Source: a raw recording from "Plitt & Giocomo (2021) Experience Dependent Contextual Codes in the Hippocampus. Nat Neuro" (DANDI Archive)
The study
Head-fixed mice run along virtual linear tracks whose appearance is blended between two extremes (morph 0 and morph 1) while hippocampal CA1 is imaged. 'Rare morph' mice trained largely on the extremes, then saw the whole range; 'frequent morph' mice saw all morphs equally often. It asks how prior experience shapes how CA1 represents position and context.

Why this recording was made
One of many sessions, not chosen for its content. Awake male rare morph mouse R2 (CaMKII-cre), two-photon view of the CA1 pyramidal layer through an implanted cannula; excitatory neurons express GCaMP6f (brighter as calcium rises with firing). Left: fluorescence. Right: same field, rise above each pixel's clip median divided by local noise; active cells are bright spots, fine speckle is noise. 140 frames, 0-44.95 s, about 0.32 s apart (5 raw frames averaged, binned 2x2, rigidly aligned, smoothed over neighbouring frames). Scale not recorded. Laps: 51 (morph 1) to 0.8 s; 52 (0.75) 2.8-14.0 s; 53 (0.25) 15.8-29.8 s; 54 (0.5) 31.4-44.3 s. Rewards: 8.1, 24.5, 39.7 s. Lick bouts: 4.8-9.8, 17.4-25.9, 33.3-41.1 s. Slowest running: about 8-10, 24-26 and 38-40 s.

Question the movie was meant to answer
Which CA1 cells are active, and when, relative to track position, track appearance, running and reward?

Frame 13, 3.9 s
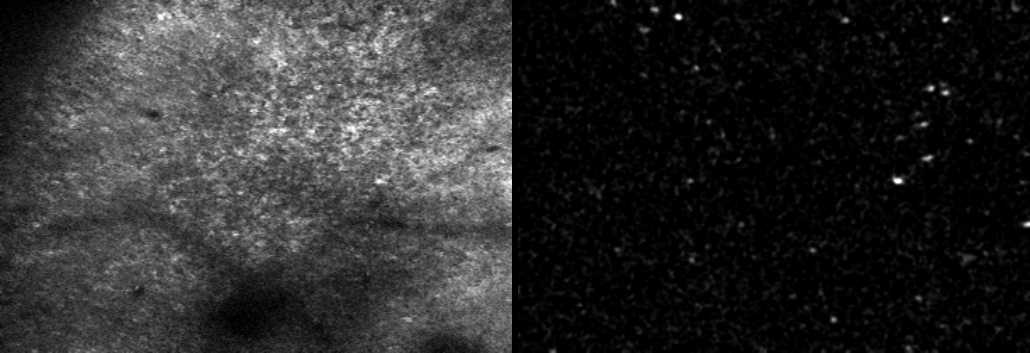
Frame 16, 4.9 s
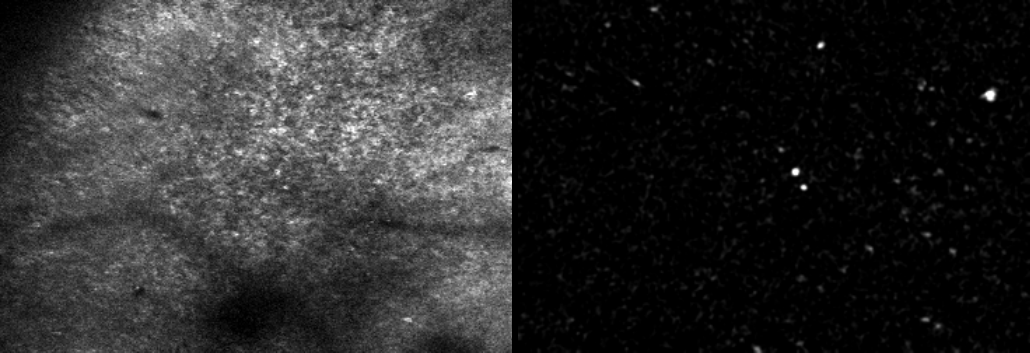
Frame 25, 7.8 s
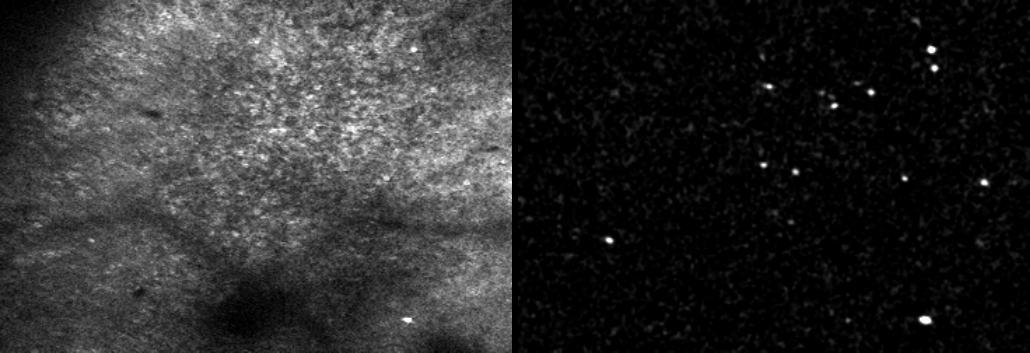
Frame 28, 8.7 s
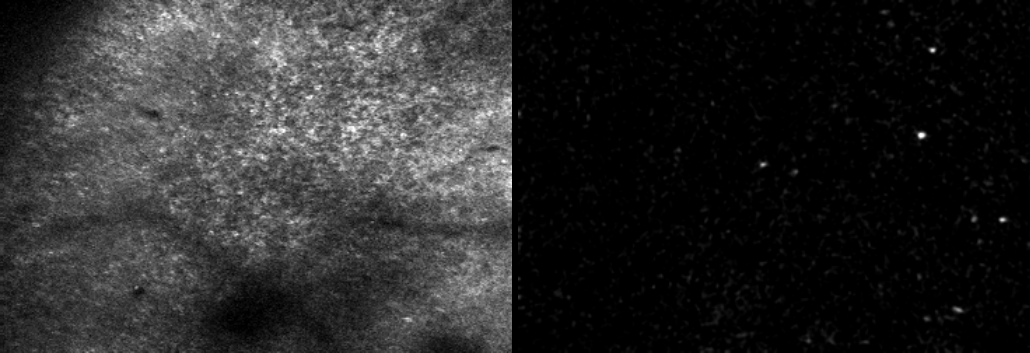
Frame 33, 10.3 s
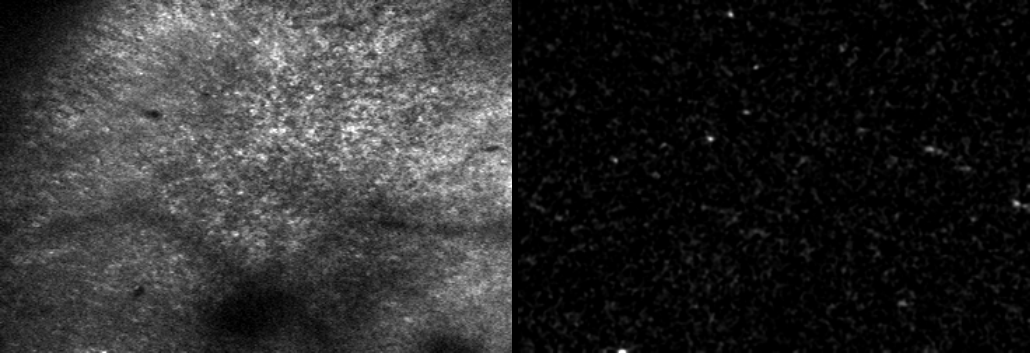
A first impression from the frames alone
Early-gap cells keep a trace of the map just used before common gap activity takes over. Seen: a left-centre spot appears at 1.0, 13.9-14.2 and, faintly, 45.0 s, and a right-field spot of the cluster at 14.2 s also appears at 1.0 and 45.0 s. These moments follow morphs 1, 0.75 and 0.5. Neither is evident at 30.1 s, after 0.25, where other cells fire. The common left-field cell then comes on in every complete gap. The lingering signal is not just GCaMP6f decay, because some of these cells rise around or after lap end. Inference: CA1 may hold context identity for about a second without the track, then converge on a shared waiting state.

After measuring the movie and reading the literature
Track-end cell pattern spills briefly into the gap
In one mouse, the memory-area cells glowing just after it left a virtual track matched across laps that had used the same pattern of activity and not the one lap that had not, but most of this is track-end firing fading away, and none of it needs firing later than about 0.3 s into the gap in 57 of 58 cell events.

Some tests come out against the idea or cannot be run. Firing for about a second without the track is not supported: of 58 active cell events in the four early gaps, 44 fit with no firing after lap end and 57 with firing to +0.3 s at most. What the mouse saw in the gap is unknown, since the source paper could not be opened. Decoding needs far more than the 2-4 gaps in each clip.

The observation itself is right. The left-centre cell rises only at the ends of laps 51, 52 and 54, and 3 of 4 measured right-field cells do likewise; none does so after lap 53. It is a population effect: 3 of 3 pairs among gaps 51, 52 and 54 correlate at 0.62-0.74, and 3 of 3 pairs with gap 53 at about zero, although gap 53 has 17 active cells. No random choice of times imitated this.

The grouping follows the map in use better than the nominal morph: the 0.5 lap resembled the 0.75 lap over 15-255 cm and near the end, though not at 285-375 cm. It repeats in the same mouse's other session (two morph 1 gaps match, the morph 0 gap does not), and R3's three morph 0 gaps match each other. In all, 7 of 7 same-map pairs match and 0 of 5 different-map pairs do. The second figure comes from one mouse and only two odd gaps, one after an unrewarded lap. F5 is no use as a negative, since even its same-morph laps do not match.

Most plausibly this is the end-of-track map carrying across lap end. The split is present 0.45 s earlier, and averaging, smoothing and indicator decay lengthen it. Decay is probably not everything: 14 of 58 events, 9 with 0.1 s tolerance, need some later firing. Cell (383,147) does on 3 of 3 laps and (391,114) on 2 of 3, against 1 misfit in 100 simulated events. Whether scenery, distance or memory drives them is untested.

Convergence on a shared waiting state is seen in this clip: correlation between gap 53 and the others climbs from about 0.1 to 0.40-0.52 by 1.3 s, even without the bright common cell. It could as well be approach to the common track start, and it failed after the 11-s gap in R2's other session: 1 of 2.

The nearest paper opened is Sun et al. (PMC11964937), where track starts and ends around a dark teleport stay correlated across tracks; Sosa et al. (PMC12229899) show CA1 sequences entering a teleport zone. What is left as new is small: in one mouse, the track end and the first tenths of a second of the gap remain map-specific. I found no report sorting gap cells by the track just left, but the search was short.

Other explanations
1. Indicator decay plus frame smoothing of track-end place cells. For: split precedes lap end; 44 of 58 events need no later firing, 57 of 58 none beyond +0.3 s. Against: 14 of 58 misfit at the recorded lap end, 9 of 58 with 0.1 s tolerance; these include the common gap cell and single-lap cells as well as the two map-specific ones. Main source of the 'lingering' signal: 75%; sole source: 25%.
2. Place coding of scenery or distance past 450 cm, without memory. For: repeats at the same lag while running at 47-70 cm/s. Against: nothing decisive; the gap view is unknown. Not exclusive with 1. 45%.
3. Lap-to-lap instability of the low-morph code rather than map identity. For: only one low-morph gap per R2 session; laps 39 (0) and 40 (0.25) do not match on track (-0.09 to 0.03). Against: laps 53 and 39 have strong, sequenced ensembles, not noise. 15%.
4. Running or reward history. Speeds near lap end 47-50, 53-61, 59-70, 49 cm/s; reward-to-end 5.9, 5.3, 4.6 s for 52/53/54: neither isolates 53. But lap 39 was unrewarded, so R2's second contrast is confounded. 12%.
5. Chance odd-one-out. With four gaps the odd one is the low-morph lap one time in four; one repeat in R2. 8%.
6. Focus, motion or display artefact. 1-2%.

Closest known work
Nearest: PMC11964937 (Sun et al. 2025; passages opened). CA1 in two similar virtual tracks separated by 2 s of dark teleportation; tracks orthogonalise while track start and end stay correlated in most mice. Same: common activity near the gap and track start. Differs, and what is left as new: in two R2 sessions the track end and first tenths of a second of the gap stay separate by map.
PMC12229899 (Sosa, Plitt & Giocomo 2025; passages opened): reward-relative CA1 sequences extend sparsely into a gray teleport zone. Same: CA1 gap activity, same lab. Differs: the passages read do not sort gap cells by the track just left.
PMC5575492 (Mark et al. 2017; passages opened): model of CA3 flicker after a cue switch (Jezek 2011, described there, itself not opened). Same: short history of the old map. Differs: CA3, no gap.
PMC12617488 (2025; passages opened): context-selective CA1; gray zones between corridors were left out of tuning and decoding.
PMC7229120 (passages opened): splitter cells carrying prior trajectory in alternation. Same kind; different task.

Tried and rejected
Went against the reading: 
- firing for a second after lap end not needed (57 of 58 events fit with firing to +0.3 s); median inferred fraction after lap end 0.32-0.40. 
- F5 rejected as a negative case. 
- R2's 11-s gap after lap 39: the late ensemble of gaps 37/38 did not appear (r at most 0.02; 12 of its 13 cells stayed at or below 3.2 MAD). 
- Laps 52 and 54 lose similarity at 285-375 cm (-0.02 to 0.05), so 'same map' is not continuous; R3's same-morph laps also fall to -0.04 to 0.10 at 195-345 cm, with rewards at different or equal positions, so this does not by itself mean a map change. 
- Laps 39 and 40 do not match on track. 
- Two cells (21,132; 496,273) are shared by gaps 51 and 53. 
- Convergence is equally well described as approach to the next start (52-54: 0.41 at -0.5 s, 0.54 at start). 
- Single-burst onsets ran from -0.68 to +0.30 s; only (383,147) was positive on 3 of 3 laps; the script crashed after five cells. 
No effect: removing the common cell; focus and brightness.
Raw data: frames average 5 raw frames with 1-2-1 smoothing, which spreads a signal by about a frame each way and can carry pre-end firing into the gap; this was modelled in checks. Correlations used the fluorescence panel after undoing its gamma, not the right panel; baselines are clip medians. A single plane with no projection, so overlap of cells in depth is limited but not excluded. The 45-s excerpt limits each clip to 2-4 gaps and cuts the last one.

